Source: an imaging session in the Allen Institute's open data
# The busiest cells in this patch of visual cortex fire between the pictures

A mouse watches familiar photographs flash on a screen, with half a second of plain grey between them. One would expect the most active neurons in its primary visual cortex to be those that answer the photographs. In this recording of 156 excitatory cells, the three most active are switched off by them. They belong to a group of seven, called gap cells here, that begin firing 100 to 300 ms after a picture has vanished and are silenced by the next.

These seven produce over a third of the activity recorded during the hour of pictures. Which of them fires depends on which picture has just gone, so the blank interval holds a short-lived trace of the last thing seen. The same few cells supply most of what would otherwise look like the circuit's response to a missing picture.

## The circuit and the experiment

Excitatory cells in layer 2/3 of primary visual cortex combine input from layer 4, from their neighbours and from other areas, and pass the result to higher visual cortex. Inhibition keeps their firing sparse. Two kinds of inhibitory neuron matter below. Somatostatin cells inhibit excitatory cells, and VIP cells inhibit somatostatin cells, so VIP activity can release excitatory cells from inhibition. Neither kind was recorded here.

The cells lay 175 µm deep, in a field of about 350 by 400 µm, in a 97-day-old male mouse from the Allen Institute's Visual Behavior project. They carried the calcium indicator GCaMP6f and were imaged 31 times a second. Percentage responses are changes in fluorescence. An "event" is a sudden rise in calcium, probably a short burst of spikes, and "activity" is the summed size of events.

The mouse had been trained to lick when a repeating picture changed, and had seen these eight pictures in nine earlier sessions. This was its first passive session with them, with no reward on offer. Each picture appeared for 250 ms, every 750 ms. In one hour the picture changed 348 times and was left out 172 times. Five minutes of steady grey came before and after, and a 30-second film, shown ten times, ended the session. The mouse ran on a disc for about a quarter of the hour.

## 1. Three groups of cells divide up each cycle

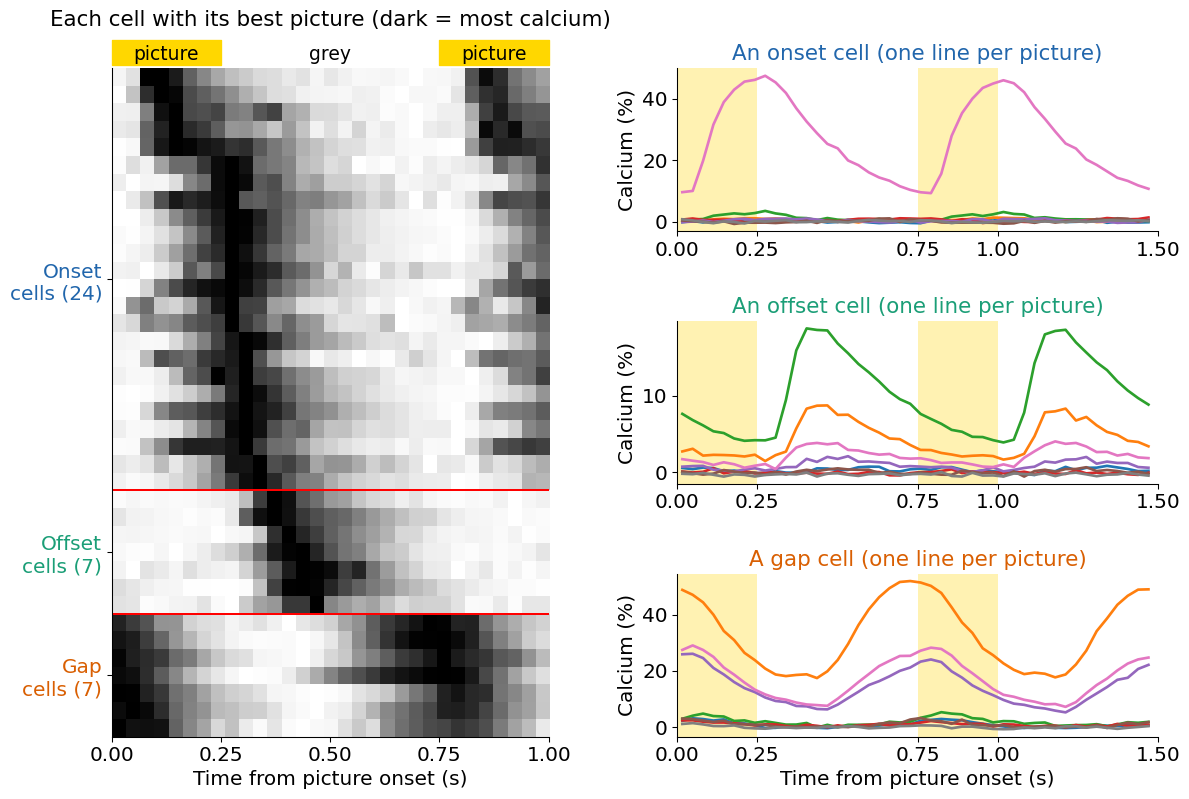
Thirty-eight cells (24%) responded reliably to at least one picture with an average rise of 2% or more. None passed that test when the picture times were scrambled. The responders took turns, as the left panel shows.

Twenty-four onset cells answered the picture itself, typically reaching half their peak 130 ms after it appeared. They were very selective: 20 answered just one of the eight pictures. Seven offset cells answered a picture's disappearance, reaching half their peak about 100 ms after it ended. The seven gap cells reached half their peak 230 to 410 ms after it ended, and their calcium was highest just as the next picture came on.

The gap cells are 4.5% of the recorded cells but gave 38% of their activity during the hour, and the three busiest alone gave 31%. The group's share swung from 8% once a picture had taken effect to 69% in the last quarter second of grey. The three busiest produced 18 to 30 events a minute, against 0.9 for the median cell. Calcium imaging favours cells that fire in bursts, so their share of actual spikes could be smaller.

The same seven stood out in two separate halves of the trials. The tissue around them brightened by less than 1% in the gap while they brightened by 3 to 31%, and sideways movement of the brain in time with the flashes was negligible. Four, including the three busiest, are clearly cell bodies. The other three are less distinct, and one may include a passing dendrite.

They do not form a tight assembly. They lay 80 to 340 µm apart, and their trial-to-trial fluctuations were mostly unrelated (median correlation 0.02). Each probably gets its timing from the stimulus, with little help from the others.

## 2. Pictures switch the gap cells off, whether expected or not

Firing that builds before a predictable picture looks like anticipation. But the gap cells needed no rhythm to fire. On steady grey they gave 49% of the field's activity, and were about six times as active in the aroused mouse as in quiet rest. The film, which has no blank intervals, held the group to a fifth of its grey-screen level at comparable running and pupil size, although two fired strongly at particular moments in it.

A flashed picture began to shut them down within about 100 ms, and all eight pictures did so. The summed activity of six of the seven fell to 7% of its end-of-gap level when the picture repeated, and to 9% when a different one appeared. When nothing appeared, it rose to 130%. A cell signalling "the picture I expected is not here" should have kept firing through the wrong picture, and these did not. The seventh, the one that may include a dendrite, was excited by two of the pictures and fired in the gap after others.

The simplest reading is that these cells are free to fire on a blank screen and inhibited by visual contrast. Other work offers a route. VIP cells are suppressed by high contrast, somatostatin cells have the complementary tuning, and layer 2/3 holds more excitatory cells that prefer low contrast than deeper layers do (Millman et al., 2020, eLife). In this same task, VIP cells ramp up between familiar pictures and are suppressed by each one, a pattern that was rare in excitatory cells (Garrett et al., 2020, eLife). My guess is that the gap cells are the excitatory cells most strongly released by that VIP rhythm. This session shows that cells with this pattern can be rare and still account for much of the activity in one field.

## 3. The gap carries the identity of the last picture

A general release from inhibition cannot be the whole explanation, because gap cells are selective. The one at the lower right of the first figure produced an event in 41%, 29% and 22% of the gaps after three particular pictures, and in only 2 to 4% of gaps after the other five. The grey screen was the same in every case. The seven cells had four different favourites among them, and each kept its preferences from the first half hour to the second (correlations of 0.92 to 0.99).

In the last quarter second of a single gap, the estimated firing of these seven cells identified the preceding picture on 33% of held-out trials. Chance is 12.5%, and shuffled labels never exceeded 15%. The other 149 cells together managed 21%. The trace is modest beside the 65% that the whole population achieved while the picture was on.

The trace is more than lingering calcium, since fluorescence in these cells falls during the picture and rises afresh afterwards. Using only newly detected events, the seven still beat the rest, 26% to 17%. Running, pupil size, gaze and brain movement together identified the picture no better than chance.

The probable mechanism is a selective after-effect. A picture may fatigue the particular inhibitory inputs it drives, leaving their targets briefly more excitable once it ends. An afterimage inherited from the retina or thalamus would look much the same, and this recording cannot separate the two. Nor does it show that the mouse uses the trace. A model that stores the last picture in weakened synapses fits neural activity and errors in this task better than one that stores it in persistent firing (Hu et al., 2021, PLoS Computational Biology). The gap cells could be such a hidden store becoming visible as firing.

## 4. A missing picture lets the gap cells run on

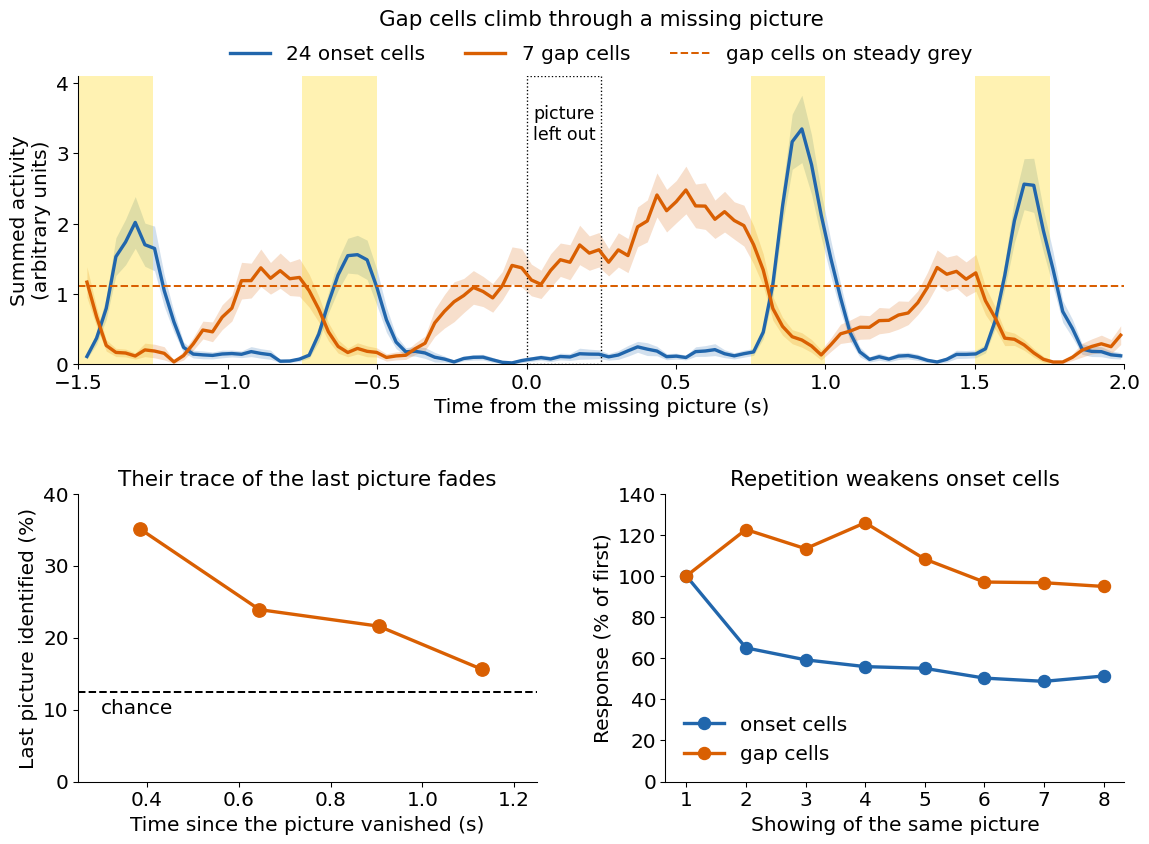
When a picture was left out, the grey lasted 1.25 seconds. The onset cells stayed almost silent, at a tenth of their usual activity, so they did not replay the expected picture. The gap cells' summed activity went on climbing, with no obvious step at the moment the picture was due (top panel, pictures in yellow). It reached 1.8 times its level at the end of an ordinary gap, and made up 69% of the field's activity during the omission. Five of the seven rose.

This average hides two time courses. After their favourite pictures, the two busiest cells fired an early burst that fell to less than half by itself, with no picture to stop it. Their slow climb came after the other pictures.

So as the group's firing grew, its message faded (lower left). On these trials the gap cells identified the last picture 35% of the time about 0.4 seconds after it vanished, 24% at 0.65 seconds and 22% at 0.9 seconds. By 1.1 seconds the figure was 16%, no longer distinguishable from chance. The trace therefore lasts about a second, long enough to bridge the usual gap.

An uninterrupted ramp agrees with electrical recordings from this task, in which visual cortical firing climbed through omissions without a response timed to the missing picture (Nitzan and Buzsáki, 2025, Science Advances). Two observations suggest that it is more than a return to rest. First, the gap cells overshot, reaching 1.9 times their steady-grey activity at matched running and pupil size (95% interval 1.5 to 2.3). Second, one dim cell outside the group strongly favoured omissions. It produced an event in 19% of them, against 1.3% of ordinary cycles and 4.5% of equal stretches of steady grey.

That cell might seem to detect a violated expectation. But over half of its events during the hour fell in ordinary cycles, mostly in the last quarter second of grey, so it is more probably a slow gap cell. A slow rebound from inhibition would explain both observations, and testing that would need gaps of varying length.

## 5. Repetition wears down onset cells and largely spares gap cells

A changed picture evoked 2.6 times as much population activity as the flash before it, although changes earned nothing that day. This standard effect fits adaptation. Onset cells fell to 65% of their first response on the second showing and to about half by the sixth, and 22 of the 24 declined (lower right of the second figure). Surprise at a new picture is not required: the same picture, returning after an omission, evoked twice the activity of a well-repeated one.

The gap cells showed no consistent decline. Depending on the measure, their first response was typically 0.9 to 1.3 times their later ones, compared with 1.9 to 3.2 times for onset cells. Two of the less active gap cells were exceptions, responding about two to five times as strongly after the first showing. For the group, a single showing was enough to set up the after-effect, which argues against a prediction assembled over repeats. From flash to flash, onset cells emphasise what is new, while gap cells keep reporting what was just there.

The groups also diverged over the hour. With the pupil wide, onset responses late in the hour were typically 60% of their early size, while gap responses were 118%. The mouse ran more and held its eye slightly differently late on, so slow habituation is only one possible cause.

## 6. Arousal lifts most responses, and running pulls two gap cells apart

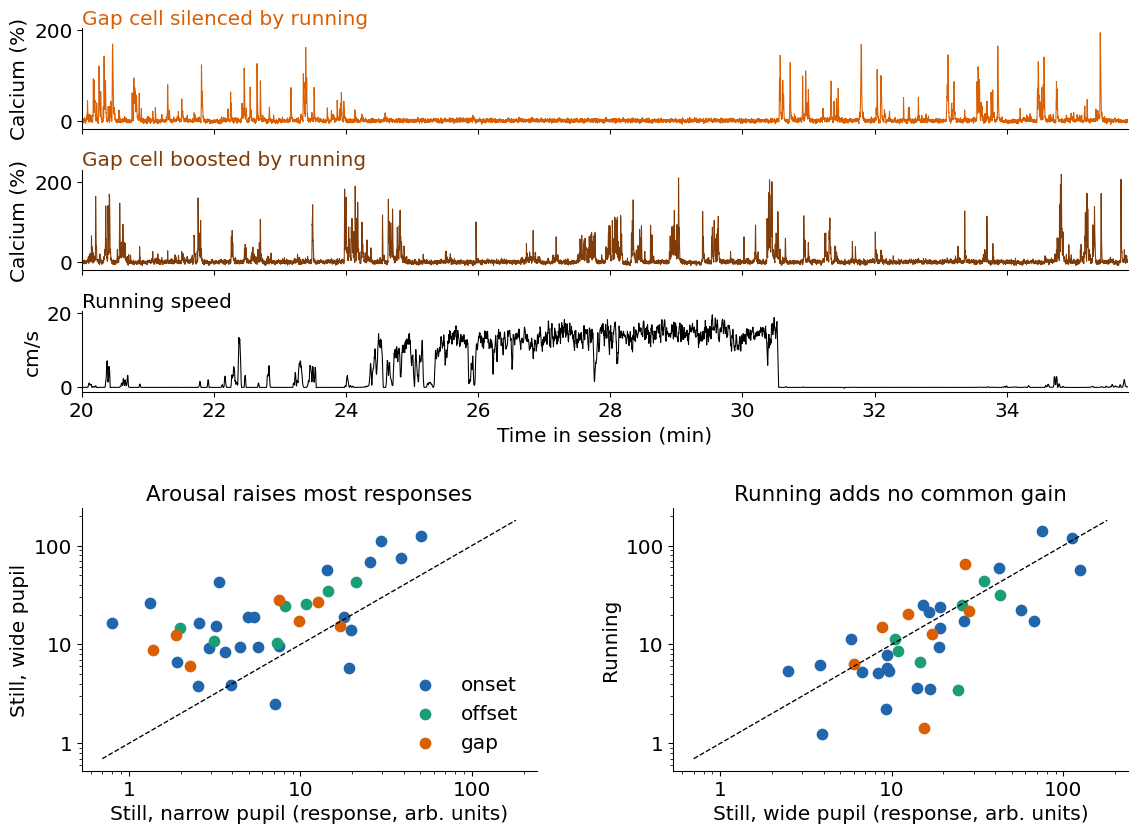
Responses during running were typically twice those in quiet rest, as commonly reported. But this mouse also spent 22% of the hour standing still with its pupil almost as wide as when it ran, which helps separate arousal from locomotion.

In the still mouse, a wide pupil went with responses 2.6 times as large as a narrow one, and 34 of the 38 responders shifted that way (lower left). Seventeen were individually significant after allowing for gaze and time in the session, and one went significantly the other way. Running added no common gain on top of this. The typical running response was, if anything, smaller, at 0.8 times the alert, still one (lower right).

The shared gain therefore follows arousal, plausibly through acetylcholine or noradrenaline. A wider pupil also admits more light, and a stationary mouse can still fidget, so those contributions remain open.

Running itself seemed to push about a quarter of the responders up or down, onset and offset cells among them. Two of the three busiest gap cells went opposite ways (top traces). One responded 2.4 times as strongly during running as during alert stillness. The other nearly stopped. It produced 20 events a minute in quiet rest, 24 in alert stillness and 1.1 during running. Through one run of more than five minutes it produced none, then resumed as soon as the mouse halted. Running silenced it on steady grey too.

Cells across the field kept their resting brightness during running, which argues against a shift of focus. The silenced cell's four nearest neighbours also grew quieter, so a local influence, neural or mechanical, cannot be excluded. Mixed effects of locomotion on excitatory cells are well known (Dipoppa et al., 2018, Neuron), and probably reflect each cell's balance of added excitation and added inhibition. Here the consequence is that the cells carrying the trace of the last picture change with behaviour. The trace itself survives: the gap cells identified the picture 45% of the time during running, 32% in alert stillness and 24% in quiet rest.

## 7. Many cells that ignore the pictures answer something else

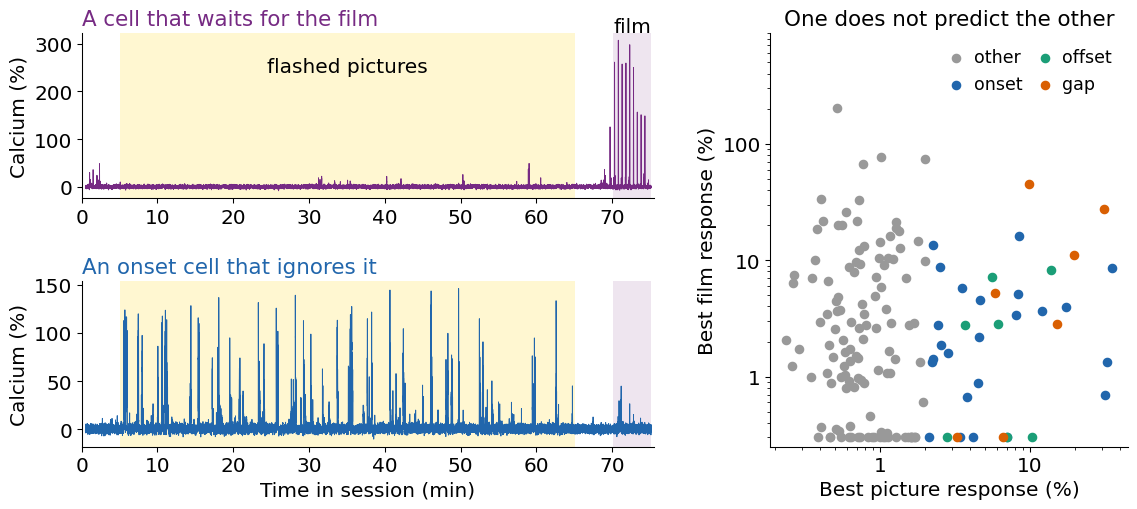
Three quarters of the cells had no substantial response to any of the eight pictures. The film showed that many were capable of one. Fifty cells responded repeatably to some moment in it with a rise of at least 5%. They made up 32% of the picture responders and 32% of the rest. The size of a cell's best picture response said nothing about its best film response (rank correlation −0.04), and eight of the ten strongest film responders had failed the picture test.

The most striking produced only 24 events in the whole hour of pictures, and one large burst on the grey that followed (upper trace). It then brightened by 150 to 300% at the same moment, ten seconds into the film, on nine of ten showings. Narrow tuning is the likely explanation: eight still pictures offer few patterns, and none of them moves.

Eighty cells (51%) met neither criterion. Of these, 79 produced clear calcium transients, typically 23 in the 75 minutes, though wholly silent cells would mostly have gone undetected. Seventy showed some faint locking to pictures or film, too small to separate confidently from the glow of surrounding fibres. During the hour of pictures, cells without a picture response produced about 35% fewer transients during running than during stillness. This may help picture responses stand out, but running brought no such drop on steady grey.

## What this session adds

In this patch of cortex, a blank screen is an active condition with its own cells. Pictures drive a sparse, quickly adapting set of onset cells and suppress a handful of very active gap cells. When the picture ends, the gap cells recover in a pattern that reflects what was shown, lose that pattern in about a second, and as a group overshoot if nothing arrives to stop them.

This rests on seven cells, dominated by three, in one field of one mouse. Inhibition followed by a selective rebound is the most economical explanation, but it is an inference. Whether training produced these cells, and whether they behave the same way with unfamiliar pictures or when reward is at stake, cannot be learned from this one passive hour.

